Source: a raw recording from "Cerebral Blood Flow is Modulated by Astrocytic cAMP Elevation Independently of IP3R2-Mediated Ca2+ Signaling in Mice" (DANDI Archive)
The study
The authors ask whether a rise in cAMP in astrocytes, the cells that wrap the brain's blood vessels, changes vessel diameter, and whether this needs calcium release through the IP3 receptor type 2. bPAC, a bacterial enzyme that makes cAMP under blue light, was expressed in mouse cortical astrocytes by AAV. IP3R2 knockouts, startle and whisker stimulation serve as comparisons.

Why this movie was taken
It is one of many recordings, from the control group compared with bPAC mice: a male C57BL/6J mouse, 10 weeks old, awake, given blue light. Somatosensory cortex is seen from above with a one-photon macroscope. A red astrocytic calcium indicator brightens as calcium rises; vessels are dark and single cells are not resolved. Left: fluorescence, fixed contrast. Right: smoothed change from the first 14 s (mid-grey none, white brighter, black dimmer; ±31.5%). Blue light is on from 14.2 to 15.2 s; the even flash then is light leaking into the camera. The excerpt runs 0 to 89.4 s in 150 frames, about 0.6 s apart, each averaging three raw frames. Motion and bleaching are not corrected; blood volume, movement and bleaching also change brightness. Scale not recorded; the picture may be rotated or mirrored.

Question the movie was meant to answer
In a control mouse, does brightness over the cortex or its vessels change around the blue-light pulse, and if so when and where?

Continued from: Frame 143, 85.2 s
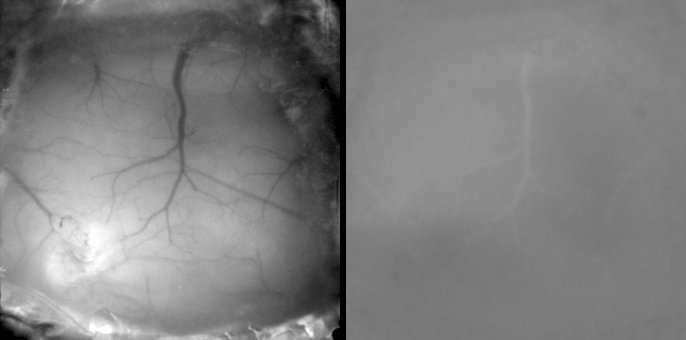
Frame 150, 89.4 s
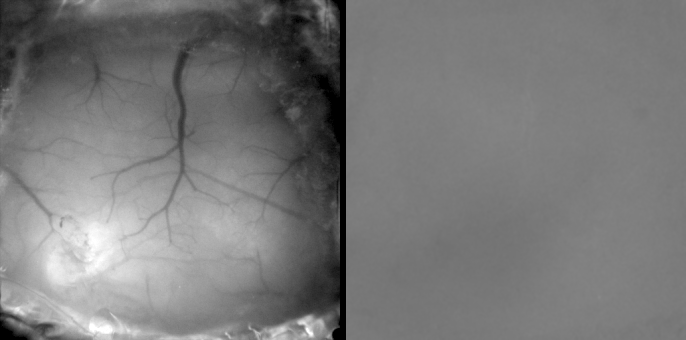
Astrocytes across the cortex complete the sixth rise, probably again of calcium. It peaks at 85.8-86.4 s at about 9% above baseline in the territory between trunk and side vessel, then fades in place there. Tissue across the trunk, farther from its root, peaks later, near 87.6 s, at about 4%. Because the cortex started so low, this is the largest gain since the first event, about 16 points in the territory and 12 over the field. By 89.4 s the field is near baseline or slightly below, with tissue around the trunk's lower branches again lowest. This return within about 4 s could combine calcium clearance with refilling blood.

The trunk's light trace is strongest at 85.2-85.8 s, weaker at 86.4 s and nearly gone by 87.6 s; the side vessel looks barely darker from 87.6 s. The light-then-dark order recurs, but trunk width does not visibly change.

Over the whole movie, the largest rise came seconds after the pulse without bPAC, so a startle-like response is plausible. Smaller later rises occur without light, and in another awake recording of this mouse a rise of comparable size came before the pulse and none began for about 7 s after it. One pulse therefore cannot prove causation.

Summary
Cortical astrocytes carry a calcium indicator, while overlying vessels absorb light through haemoglobin, so brightness mixes calcium with blood content and movement. The cortex was quiet until 13.8 s, with whole-field drifts of no more than about 1.5%. The blue pulse brightened everything, and this was gone by 15.6 s, as light leak would be. Astrocytes then probably underwent a shared calcium rise: slow from about 16 s, 7% by 17.4 s, steep through 18.6-19.2 s and peaking near 19.8 s above the map's 31.5% ceiling in places. It grew in place on both sides of the trunk without a resolved travelling front, which suits a common drive such as arousal-related noradrenaline. The signal fell to a few percent by 24.6 s and slightly below baseline by 28.8 s. Weaker shared rises peaked near 39.6, 53.4, 62.4, 66.6 and 86 s, reaching 8-11% above baseline on the bright patch's side and less across the trunk. Vessel traces lightened and darkened without clear width changes.

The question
The movie answers partly. Brightness over the cortex clearly changes after the pulse: it exceeds earlier swings by 16.2 s, peaks near 19.8 s and is nearly back by 24.6 s. The 14.4-15.0 s flash is not a response. Without bPAC, light-made cAMP is not expected, so startle, warming or coincidental arousal could be the cause. Coincidence is a serious alternative: tissue and trunk were already lightening slightly from 12.6-13.2 s, and smaller rises recur from 36.6 s. In another awake recording of the same mouse, a rise of more than 20 points came before the pulse and none began for about 7 s after it; under anaesthesia, with a briefer pulse, its cortex only faded smoothly by about 3%. The trunk and branches look lighter during the rise (18.6 s) and darker than the surrounding tissue from about 21 to 22 s. Sideways movement is too small to explain these traces, but similar ones occur without light. Neither constriction nor dilation is shown.

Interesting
1. The trunk lightens before each tissue peak, by about 0.6-1.8 s in all six rises, losing roughly 8-16% of its contrast, then darkens or fades (18.6-22.2, 37.8-40.8, 84.0-88.8 s). The same order appears in the other awake recording of this mouse, with no light just before. Draining veins lose haemoglobin early in locomotion (PMC11931294), so blood may empty and refill with each arousal bout and add to the apparent calcium signal. The order is convincing, its cause uncertain. Behaviour tracking, a calcium-insensitive reference channel and vessel-diameter imaging would test it.

2. Territory between trunk and side vessel repeatedly responds most, whereas tissue around the lower branches starts at nearly the same time, rises less and ends lower (24.6, 57.0, 89.4 s). Astrocyte responsiveness, drive, expression or blood absorption could differ. The pattern is fairly secure, its cause is not. Repeated trials aligned with expression and blood-volume maps would help.

3. Measured from the preceding low, later rises are about a fifth to a half of the first. Cortical astrocytes respond less to a second run within 30 s (PMC10278990), so partial refractoriness is possible, but the drive may simply be weaker. In the other awake recording of this mouse, two large rises of roughly similar size came 17 s apart, which argues against strong refractoriness. This is speculative. Paired startles at varied intervals, with pupil tracking and a noradrenaline sensor, would separate these; IP3R2 knockouts would test the calcium source.

